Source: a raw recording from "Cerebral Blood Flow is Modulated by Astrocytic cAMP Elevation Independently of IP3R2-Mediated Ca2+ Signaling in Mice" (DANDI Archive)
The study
Astrocytes wrap the brain's blood vessels. The authors ask whether raising astrocyte cAMP changes vessel diameter, and whether this needs calcium release through IP3 receptor type 2. In the test mice, cortical astrocytes express bPAC, a bacterial enzyme that makes cAMP under blue light.

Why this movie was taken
It is one of many recordings, from the comparison group for the bPAC mice. A male control mouse, 11 weeks old, under ketamine-xylazine, received 3 s of blue light (18.9 to 21.9 s). The file's strain field names an Itpr2 mutant line, but the caption, which takes precedence, says control. Somatosensory cortex is seen from above with a one-photon macroscope. Left: albumin-mScarlet in plasma, so vessels are bright. Right: smoothed change from the first 18 s, black -5% to white +5%, mid-grey none. Bright lines along both walls mean widening, dark lines narrowing; one of each means movement. Light leak can dim all vessels during the pulse; background bleaching can slowly brighten them. Clip: 0 to 119.2 s, 150 frames, each averaging four raw frames (0.8 s). Sideways shifts were corrected and broad brightness changes divided out. Scale not recorded; the view may be rotated or mirrored.

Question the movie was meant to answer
Without bPAC, does vessel width change during or after the blue light, and if so where and when?

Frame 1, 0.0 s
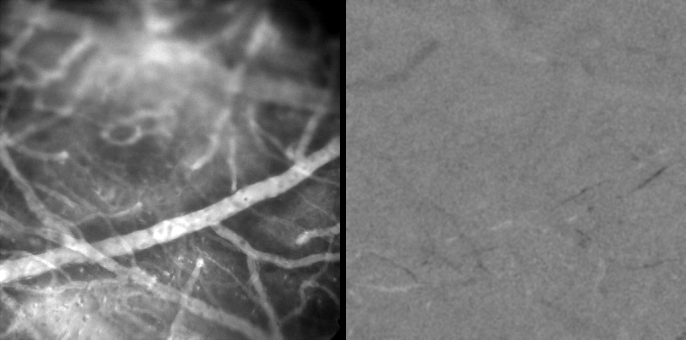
The pial vessels over somatosensory cortex carry albumin-mScarlet in their plasma, so the label outlines the lumen rather than the wall. A broad trunk crosses the field, narrower vessels join or cross it, and several branches end abruptly at bright tips, probably where they turn down into the cortex. Plasma label alone does not securely separate arteries from veins.

Arteriolar smooth muscle sets lumen width by balancing calcium-driven contraction against relaxing signals, while veins are more passive. Astrocyte endfeet, unlabelled here, ensheath vessels within the tissue and can release vasoactive signals. In test mice, blue light would make bPAC raise astrocyte cAMP. This control lacks that step, so it tests whether light, heating or spontaneous activity alters vessels unaided. In other work, blue light alone has dilated cortical arterioles, so a flat result cannot be assumed.

Nearly 19 s before the pulse, the vessels sit close to their baseline width: the change map is almost uniformly grey. Faint dark streaks along one wall of the trunk and short pale ones near the other suggest slight displacement by pulse or breathing rather than a calibre change. Slow spontaneous vasomotion could still emerge, and needs to be judged before the light arrives.

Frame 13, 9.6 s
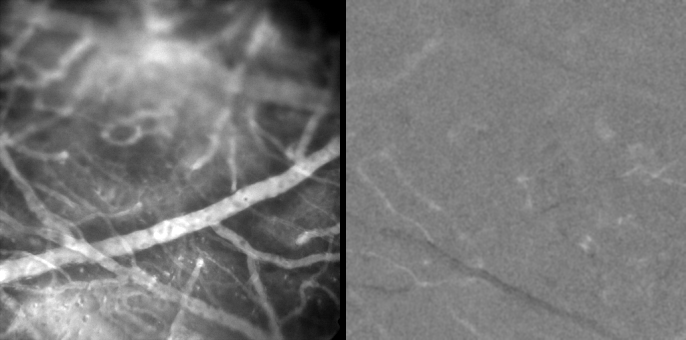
Before any blue light, individual vessels fluctuate on their own, while the trunk keeps its calibre to within about 0.3%, with only short, faint streaks along it. By 9.6 s the oblique vessel crossing the trunk has dimmed along much of its length, faintly beginning near 8 s, while several thinner vessels and branch points have brightened slightly. The dark signal forms a single band along the vessel rather than a clear line on each wall, so narrowing is not established. More tightly packed red cells may be displacing labelled plasma from its lumen.

Similar shifts came and went earlier. A thin feeder running beside the trunk flashes bright at 5.6 s and is back to normal by 6.4 s, as a short plasma-rich column would. A winding small vessel dimmed near 3 s and soon recovered, and an upper branch that began dark turned slightly pale. Such passing changes fit uneven plasma and red-cell flow, or small movements, better than sustained smooth-muscle tone. They set the background that any light response must exceed.

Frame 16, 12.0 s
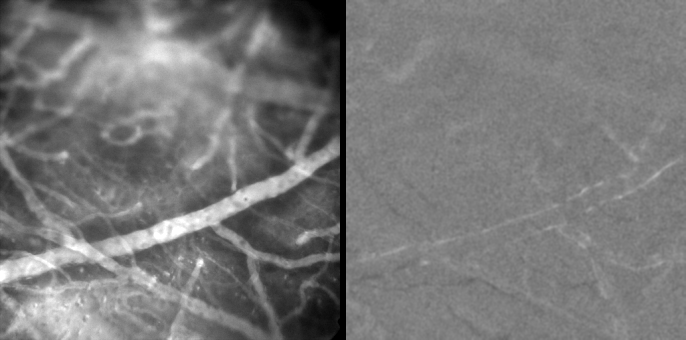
The trunk and its side branch now widen slightly together, although no blue light has been given. From 10.4 s pale lines appear along the trunk, and by 12.0 s both walls have moved outward by similar amounts; the trunk is about 0.8% and the side branch about 1.2% wider than baseline. Equal outward movement of both walls, shared by trunk and branch, fits a small relaxation of arteriolar smooth muscle better than displacement, and here it can only be spontaneous.

The oblique vessel's dimming was temporary: its dark band persists at 10.4 s, is largely gone by 11.2 s and has nearly returned to baseline by 12.0 s. This weakens the case for a sustained contraction. Meanwhile, two thin, nearly parallel vessels on its way brighten sharply at 10.4 s, stay bright at 11.2 s, then fade. The one that joins it fills as a single line, and at 11.2 s the signal continues past the junction as a narrow streak inside the oblique vessel. A plasma-rich, red-cell-poor stream entering from a tributary would look like this, so the oblique vessel is probably a venule. A curved small vessel near the trunk's far end brightens only at 10.4 s.

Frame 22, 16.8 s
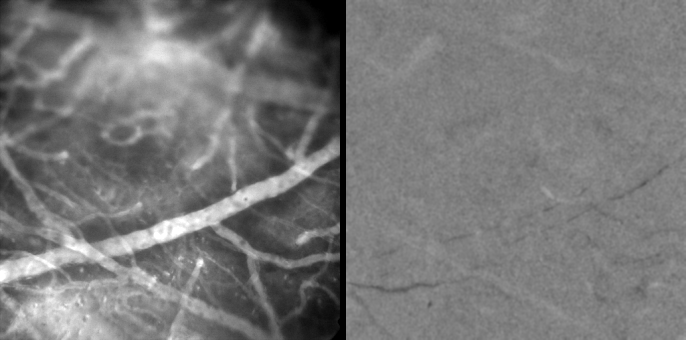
The trunk reverses its slight change before any blue light arrives. The pale lines along its walls at 12.0 s fade over about two seconds. From 15.2 s, short dark segments replace them, and by 16.8 s a dark line follows the lower wall toward the trunk's far end, with fainter dashes along the opposite wall. The side branch leaving the trunk also goes from pale to partly dark. Both walls and the branch changing in the same direction favours a small calibre swing over displacement, though the uneven dark lines leave some movement possible. Spontaneous smooth-muscle vasomotion, typically near 0.1 Hz in cortical arterioles, could produce this, but half a cycle cannot establish a rhythm.

The oblique vessel brightens at 12.8 s and again at 15.2 s, when a joining tributary brightens too, consistent with intermittent plasma-rich inflow. Beside the trunk, a thin vessel stays dark and deepens, with packed red cells or narrowing both possible.

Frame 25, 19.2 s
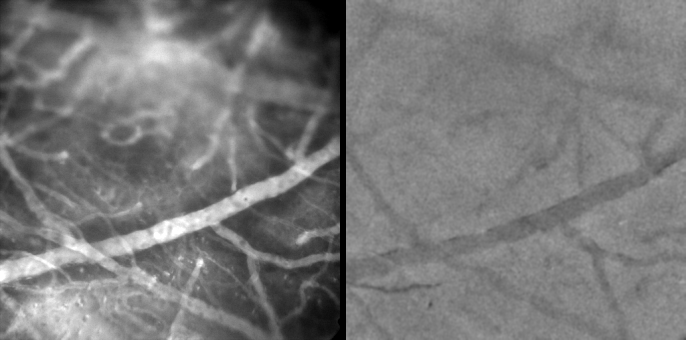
The vessels show no clear width response in the first moments of blue light. At 19.2 s, just after onset, nearly every visible lumen dims together by under 1%: trunk, side branches, oblique venule and deeper, blurred vessels. Smooth muscle cannot narrow arteries and veins alike in a fraction of a second, and packed red cells would not fill all vessels at once. The dimming also spans the lumen instead of marking its two walls. This fits light leak reducing vessel contrast, not physiology.

The trunk was already narrowing before the pulse. Dark segments shift among places along its walls, and by 18.4 s a stronger line follows the upper wall mid-trunk, with another on the lower wall toward the far end. Although these lie along different stretches, both walls have on average moved inward: the trunk is about 0.5% and the side branch about 1% narrower than baseline, so a small spontaneous rise in smooth-muscle tone fits better than displacement. The light therefore arrives near a spontaneous low point in calibre, from which some re-widening could follow unaided. A darker upper edge persists at 19.2 s, so it cannot be credited to the light. The thin vessel beside the trunk also remains dark.

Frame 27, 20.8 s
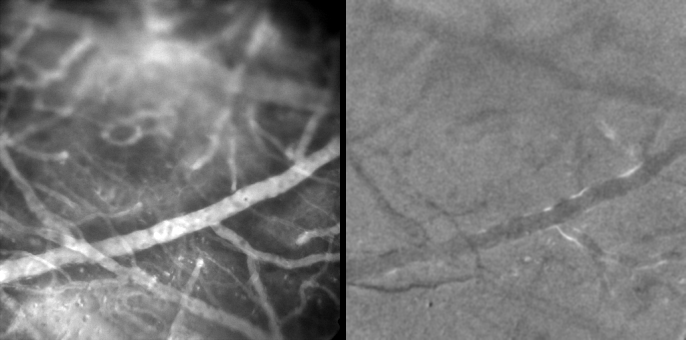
The trunk and its side branch are probably beginning to dilate during the blue light, although this mouse lacks bPAC. At 20.0 s, about 1 s into the pulse, short pale segments replace the trunk's dark upper edge; by 20.8 s they are brighter and longer, with a fainter line along part of the lower wall. The side branch brightens strongly along its outer wall, weakly opposite, and its continuation gains pale edges. Because trunk and branch extend in different directions, one rigid shift fits poorly, while light leak still dims their lumens and may hide some widening.

The oblique venule shows no comparable edges, favouring an arterial identity for the trunk. Relaxing smooth muscle would explain this; light or mild heating may lower its calcium, as proposed in other work. A rebound of the earlier spontaneous swing remains possible. The thin vessel beside the trunk darkens over a longer stretch, unlike the trunk.

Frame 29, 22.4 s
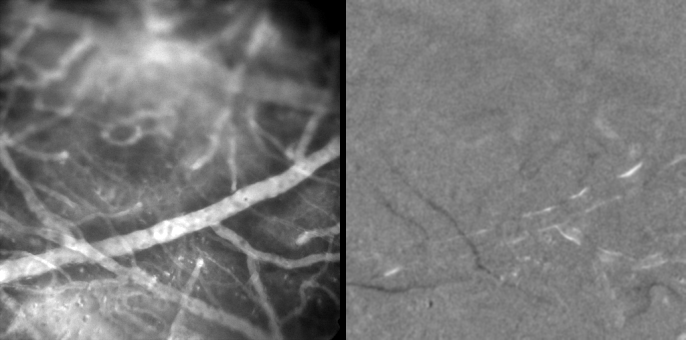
The trunk and its side branch are dilating, and the widening outlasts the blue light. By 22.4 s, just after the pulse, the dimming inside all the lumens has vanished at once, confirming light leak, yet the pale edges remain. The trunk's upper wall keeps its bright segments while the opposite wall gains a longer, fainter line, and the branch's continuation shows pale lines on both sides. The two trunk walls have moved outward by about the same amount, which argues against displacement; the trunk is now about 0.7% and the side branch about 2.5% wider than baseline. Without bPAC, light- or heat-induced relaxation of smooth muscle could drive this; because the vessels were at a spontaneous low point when the light came, an upswing of their own may contribute.

The oblique venule still shows no paired widening. Instead, a thin tributary crossing the trunk darkens at 21.6 s, and its dark streak briefly continues past the junction into the venule, probably a red-cell-rich stream. The long-dark thin vessel beside the trunk meets the same junction, which favours packed red cells there over narrowing.

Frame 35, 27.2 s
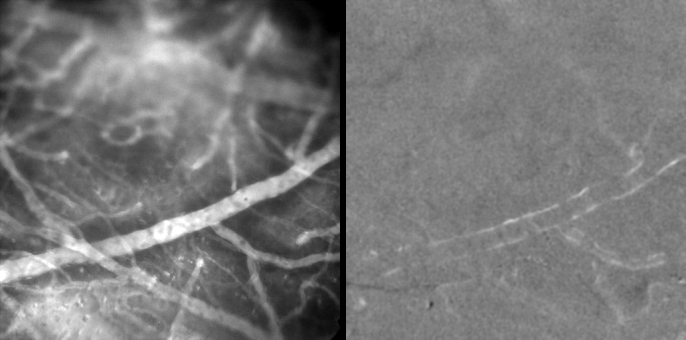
The trunk holds its dilation for more than 5 s after the blue light and widens along more of its length, while its side branch has already begun to recover. From 23.2 s both trunk walls carry pale lines past the side branch, and by 27.2 s the upper line runs almost unbroken toward the venule crossing, while the lower stays patchier. The trunk sits on a plateau about 1.2% above baseline, with its two walls moved outward equally, so displacement does not explain it. The side branch peaked near 24 s at about 2.5 to 3% and has lost roughly a third of that by 27.2 s, although its paired pale edges remain and its daughter keeps faint ones.

This widening has lasted about 7 s, longer than the roughly 3 s spontaneous widening near 12 s and about half as large again, which favours a light- or heat-evoked relaxation of smooth muscle that recovers slowly. One trial cannot exclude slow vasomotion.

The oblique venule still shows no clear paired edges. The dark streak in the tributary crossing the trunk is gone by 24.0 s and briefly, faintly returns at 25.6 s; the long-dark vessel fades unevenly too. Both fit passing red-cell streams rather than lasting narrowing.

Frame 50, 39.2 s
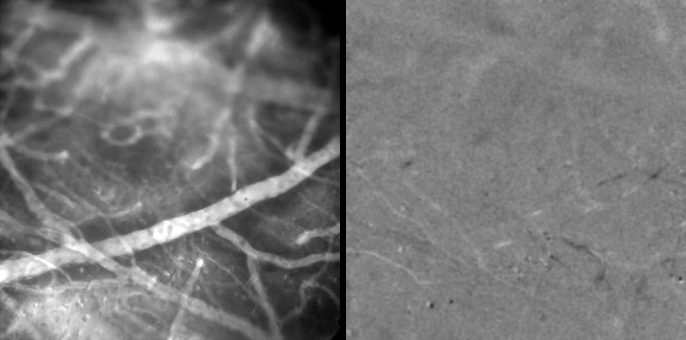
The trunk and its side branch lose nearly all of their dilation, so smooth-muscle tone has probably recovered. The trunk keeps pale lines on both walls through 31.2 s, when it is still about 1% wider than baseline; these weaken and break up from 33.6 to 36.8 s, leaving only scattered dashes by 39.2 s. The widening therefore lasted about 15 s, far beyond the 3 s pulse and the spontaneous swing near 12 s. A light- or heat-evoked relaxation followed by slow re-contraction fits best, though one trial still cannot exclude slow vasomotion.

The return is uneven. The side branch is back at baseline by about 36 s, before the trunk. A dark segment appears on the trunk's upper wall at 35.2 s opposite a pale lower wall, suggesting local displacement. The side branch darkens along its lumen at 39.2 s, but its width is not below baseline, so a passing red-cell stream explains this better than an undershoot.

The oblique venule brightens as a band at 36.8 s, favouring plasma-rich flow over widening. A winding small vessel darkens at 35.2 to 36.8 s, then largely recovers.

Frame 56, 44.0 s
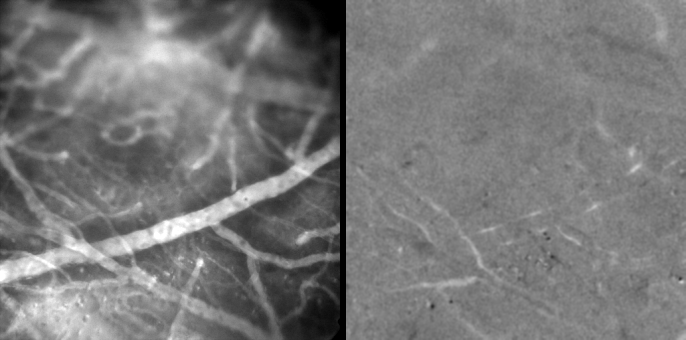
The trunk and its side branch widen slightly again about 20 s after the pulse, so the arterial tree also relaxes without a new light stimulus, probably through spontaneous smooth-muscle vasomotion. At 40.0 s the trunk is back at baseline width, its upper wall still dark while stretches of the lower wall are pale, favouring displacement. That dark line then fades, and by 43.2 s pale lines follow parts of both walls, breaking into dashes at 44.0 s. The side branch gains pale edges from 41.6 s. By 43 to 44 s the trunk is about 0.6% and the branch about 1% wider than baseline, close to the swing seen before the light and about half the dilation after it. That similarity makes a purely light-evoked explanation less secure.

Elsewhere, flow patterning dominates: one tributary brightens at 40.0 to 40.8 s, then two others light up by 44.0 s, with a thin streak continuing into the oblique venule, as plasma-rich inflow would. A small vessel meeting the trunk's upper side brightens from 40.8 s; plasma flow or widening could explain it.

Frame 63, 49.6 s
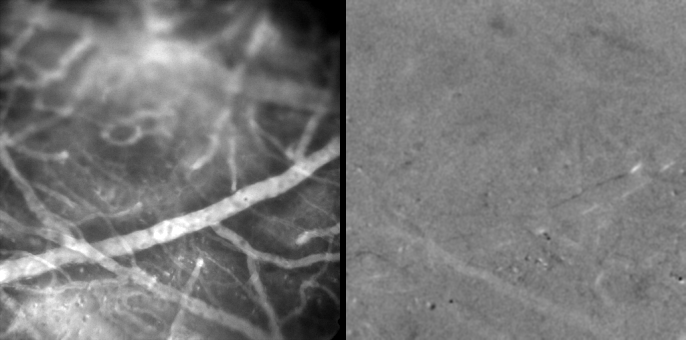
The trunk's second widening proves brief, which suits a small spontaneous vasomotor swing. It is clearest at 44.8 s, when a longer pale line runs along the upper wall and a patchier one along the lower. It then breaks into dashes but lingers until 48.0 s, giving roughly 7 s in all, against about 15 s after the light and 3 s for the swing near 12 s. That contrast keeps a light- or heat-evoked component plausible, though less sharply than a briefer rebound would. The side branch's pale edge near its origin also fades by 49.6 s. From 48.8 s, mid-trunk has a thin dark upper wall opposite pale stretches of the lower one, as at 35.2 and 40.0 s, and its width is near baseline, so it has probably shifted sideways rather than constricted.

The oblique venule brightens across its lumen by 49.6 s, without separate wall lines, as plasma-rich inflow would. Its feeders keep alternating: the one crossing the trunk goes from bright at 44.0 s to dark at 46.4 s, while another brightens, consistent with passing plasma-rich and red-cell-rich streams.

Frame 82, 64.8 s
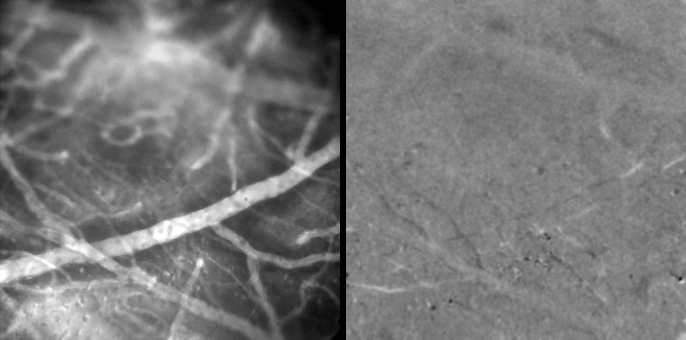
The venous network keeps receiving alternating plasma-rich and red-cell-rich streams, while the trunk shows no sustained widening. At 52.0 s two small converging vessels brighten and merge toward the oblique venule. At 54.4 s their shared segment stays bright, while a tributary crossing the trunk darkens. By 57.6 s that tributary has brightened, continuing as a narrow streak into the venule, and it is dark again at 62.4 s. At 60.0 s the merged feeder is pale upstream but dark just before the venule. Neighbouring segments of one vessel differing this way fit successive blood columns better than changing muscle tone, and support the venule identity.

The trunk has only short, mismatched segments: at 57.6 s its lower wall is pale in places opposite a faintly dark upper wall, favouring local displacement. Its dilation after the light therefore does not return in comparable form, which modestly favours an evoked component over regular vasomotion. A winding small vessel darkens near 60.0 s and recovers by 62.4 s, as it did earlier.

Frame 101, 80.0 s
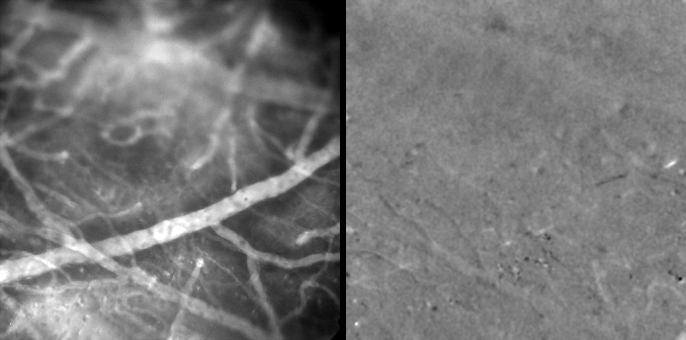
The trunk keeps roughly its baseline calibre nearly a minute after the light, to within about 0.3%, but it has probably shifted slightly sideways. Its upper wall darkens in segments from 67.2 s, and that line runs longest at 75.2 s, opposite pale stretches of the lower wall that are clearest from 69.6 to 75.2 s. Opposite changes on the two walls fit displacement of the vessel better than a change in smooth-muscle tone. By 80.0 s only a short dark upper segment and a bright spot on the lower wall near the far end remain. At 77.6 s the upper line outweighs its faint partner, yet the trunk is no narrower than at baseline. The side branch shows no lasting paired edges, so neither a late dilation nor a clear undershoot appears.

Blood columns still alternate in the small vessels. The tributary crossing the trunk is dark from 67.2 to 75.2 s and then fades, while a feeder farther along the venule brightens again at 75.2 s and is pale no longer by 80.0 s. The winding vessel goes from pale near 67 s to dark near 74 s and back by 77.6 s.

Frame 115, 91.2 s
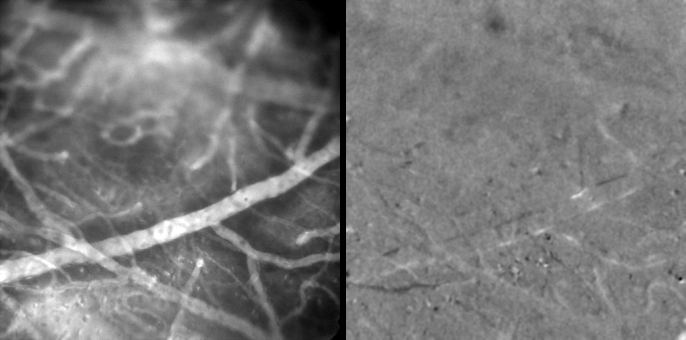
The trunk stays slightly displaced and near baseline calibre, while the side branch begins to widen a little. From 84.0 s, dark segments gather along the trunk's upper wall, longest around 85.6 to 89.6 s, and by 91.2 s pale dashes run along much of the lower wall. This continues the offset seen near 75 s, with opposite changes on the two walls, so it does not show dilation. The side branch gains faint pale stretches by 91.2 s and is then about 1% wider than baseline, mostly through its lower wall, which fits a small relaxation of its own smooth muscle on top of some shift. About 70 s after the light, nothing matches the earlier paired dilation.

Venous inflow remains patchy. The oblique venule brightens across its lumen at 81.6 s while the tributary crossing the trunk is dark; by 85.6 s that tributary is pale, and venule brightness has fallen. A lower feeder dims from 81 s, recovers only in part, then darkens strongly by 91.2 s while its downstream end stays pale. Passing red-cell-rich and plasma-rich columns explain this better than muscle tone. A thin vessel meeting the trunk brightens at its tip from 89.6 s, with its stem dark; flow or local movement could explain that.

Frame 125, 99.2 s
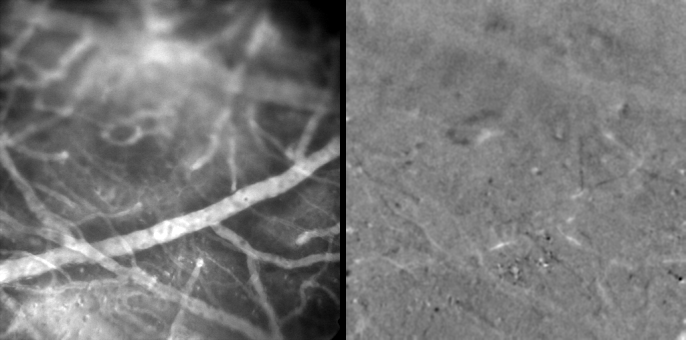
The trunk stays near baseline calibre apart from a brief widening, shared with its side branch, so no lasting late response appears. Around 92.8 to 93.6 s pale lines mark both trunk walls beyond the side branch; the trunk is about 0.4% and the branch about 1.5% wider than baseline. These lines largely fade by 95.2 s, and by 97.6 s a dark upper segment again faces a pale lower spot. That sequence fits a small spontaneous vasomotor swing followed by slight sideways shift, far shorter than the roughly 15 s dilation after the light. Only a short bright lower segment mid-trunk persists.

The lower feeder now shows blood columns moving. Its dark segment reaches the oblique venule by 92.8 s, then clears from its upstream end at 95.2 s and has mostly gone by 96.8 s, while a dark streak runs on along one side of the venule. A red-cell-rich column draining into layered venous flow explains this. The tributary crossing the trunk likewise turns from dark to pale.

A small looped vessel has been darkening gradually since the late 80s of seconds, while an adjoining segment brightens through 99.2 s. Slow, uneven sharing of red cells and plasma is likely, though local movement is possible.

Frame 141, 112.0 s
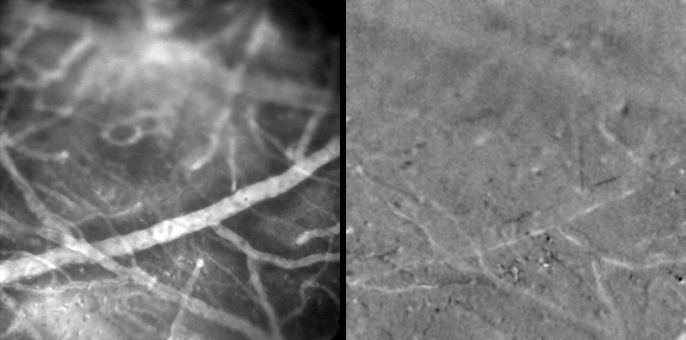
The trunk shows no late dilation to match the one after the light, but about 90 s afterwards the side branch relaxes again. From 103.2 s pale segments line the trunk's lower wall, and by 112.0 s they form a long line past mid-trunk, while parts of the upper wall are dark. Those opposite signs mostly reflect the trunk's continuing displacement; it is only about 0.3% wider than baseline. The side branch turns paler from 108.0 to 112.0 s and is then between 1 and 2% wider than baseline, mainly because its lower wall moves outward while the upper one moves slightly inward. A small spontaneous relaxation combined with some shift would explain this. It is as large as the branch's swing before the light and at least half its widening afterwards, so spontaneous tone can move this branch considerably.

Blood columns keep dividing the venous inflow. The oblique venule brightens across its lumen at 101.6 to 103.2 s, loses most of this by 108.0 s and partly regains it at 109.6 s. The tributary crossing the trunk, dark at 105.6 s, is pale by 112.0 s, its streak running on inside the venule as layered plasma-rich flow would. The lower feeder is bright at 108.0 s, but by 112.0 s only its upstream part is pale.

The small looped vessel largely recovers, so its change was temporary.

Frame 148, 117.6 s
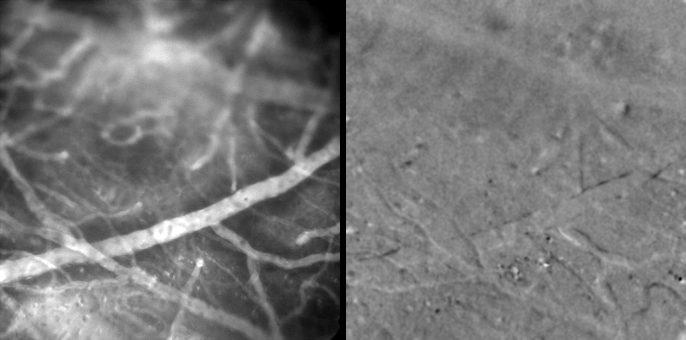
The trunk gives up its last small widening and ends about 0.5% narrower than baseline. Its lower wall is pale through 112.8 s, then fades steadily and is lost by 117.6 s, while the dark line on its upper wall lengthens at 115.2 to 116.0 s and partly persists. Both walls therefore move inward compared with 112.8 s, a loss of about 1% in width, which fits a small rise in smooth-muscle tone on top of sideways displacement. This narrowing is about as deep as the spontaneous one just before the light. The side branch also loses its late widening over the same seconds and returns to baseline width, ending with one pale and one dark wall because it is displaced as well.

The oblique venule's brightness fades by 116.8 s, and its crossing tributary turns from pale to partly dark, as plasma-rich inflow gives way. The winding small vessel darkens from 115.2 s, repeating its earlier transient dimming.

Across this control trial, the roughly 15 s paired widening that began during the light remains the clearest calibre change. Without bPAC, light or heat probably contributed, but spontaneous vasomotion cannot be excluded.

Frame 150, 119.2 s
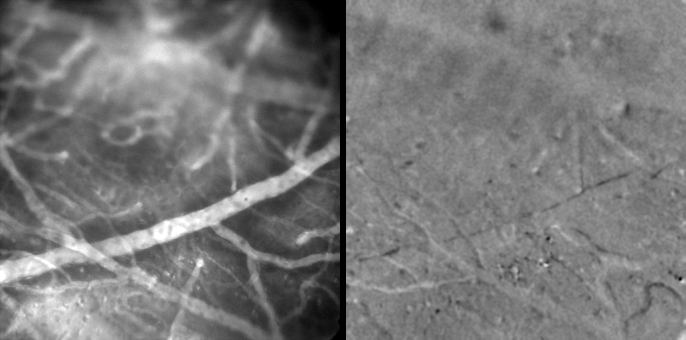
The trunk ends the trial slightly constricted, about 0.5 to 0.7% below its baseline width. The dark line on its upper wall joins into a longer, thin line by 118.4 s and mostly persists at 119.2 s, while the lower wall stays near baseline. Without a pale lower wall, sideways displacement alone cannot explain this, so a small rise in smooth-muscle tone is the likelier reading. The narrowing is no deeper than the spontaneous one just before the light and comes too long after the pulse to tie to it. The side branch keeps one pale and one dark wall, so it is still displaced, with its width at or just below baseline.

Small-vessel flow keeps shifting. The lower feeder of the oblique venule brightens along its length by 119.2 s, as plasma-rich inflow would, and a thin vessel above the trunk turns from partly dark to pale from 118.4 s. The winding vessel remains dark, so its latest dimming has not recovered before the recording ends.

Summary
Smooth muscle sets arteriolar width, while veins respond more passively. Plasma albumin-mScarlet outlines the lumens and also dims where red cells crowd. The trunk and its side branch, probably arterial, widened by about 0.8% and 1.2% near 12 s and narrowed by about 0.5% and 1% by 18.4 s, before any light. At 19.2 s all lumens dimmed together from light leak, which ended with the pulse. Trunk and branch then widened from 20.0 to 20.8 s. The branch peaked near 24 s at 2.5 to 3%, the trunk held about 1.2% from 23 to 28 s, and both were near baseline by 36 to 39 s. Smooth muscle therefore probably relaxed for about 15 s, then regained tone. A weaker widening of about 0.6% followed from 41.6 to 48 s. Later the trunk's walls often changed in opposite directions, so it mostly sat slightly displaced, while the branch widened again by 1 to 2% near 93 and 112 s. The trunk ended about 0.6% narrower than baseline. Throughout, the oblique vessel, probably a venule, received alternating plasma-rich and red-cell-rich blood without clear paired widening.

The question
Partly answered. Without bPAC, the trunk and its side branch widened from about 1 s into the light until roughly 36 to 39 s. Frames from 22.4 to 31.2 s show it best, with pale lines on both walls after light leak had gone; 19.2 s shows the leak itself, and 39.2 s the return. The oblique venule showed no clear widening. The change was small, and the light fell near a spontaneous low point in calibre, so some re-widening was due anyway. It was, however, larger and longer than any other swing in the trunk, which suggests that light or heat added to it. The swings near 12, 44, 93 and 112 s show that spontaneous vasomotion could contribute, especially in the branch. In other work, blue light alone relaxed smooth muscle and dilated arterioles but not veins [PMC5290324], and control mice dilated to a 3 s blue pulse [PMC10487464], far more strongly but awake. One trial cannot separate these causes.

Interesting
1. Plasma-rich and red-cell-rich blood seems to stay layered inside the oblique venule, where streaks continue from its feeders (11.2, 57.6 and 112.0 s). The lower feeder also drifts slowly, mostly dim from about 14 to 37 s, bright from 39 to 78 s and dim again from 81 to about 100 s. Neighbouring capillary beds may therefore drain blood of differing haematocrit. Fairly confident about the streaks; labelled red cells and fast line scans would test it.

2. The winding small vessel dims repeatedly (most clearly near 3, 36, 59, 74 and 115 s), with the last dimming unrecovered. Intermittent red-cell crowding, pericyte tone or local movement could cause this. Low confidence; two-photon imaging of red-cell flux and pericyte calcium would separate them.

3. Bright puncta lie in the tissue beside the trunk, and paired bright and dark specks appear there by about 34 s and grow more numerous to the end. Neighbouring puncta shift by very small amounts in differing directions, so one rigid drift does not explain them all, though local tissue deformation could. They may be perivascular or meningeal macrophages holding leaked albumin. Identity is a guess. A macrophage reporter such as CX3CR1-GFP, plus tracking relative to nearby vessels, would test it.

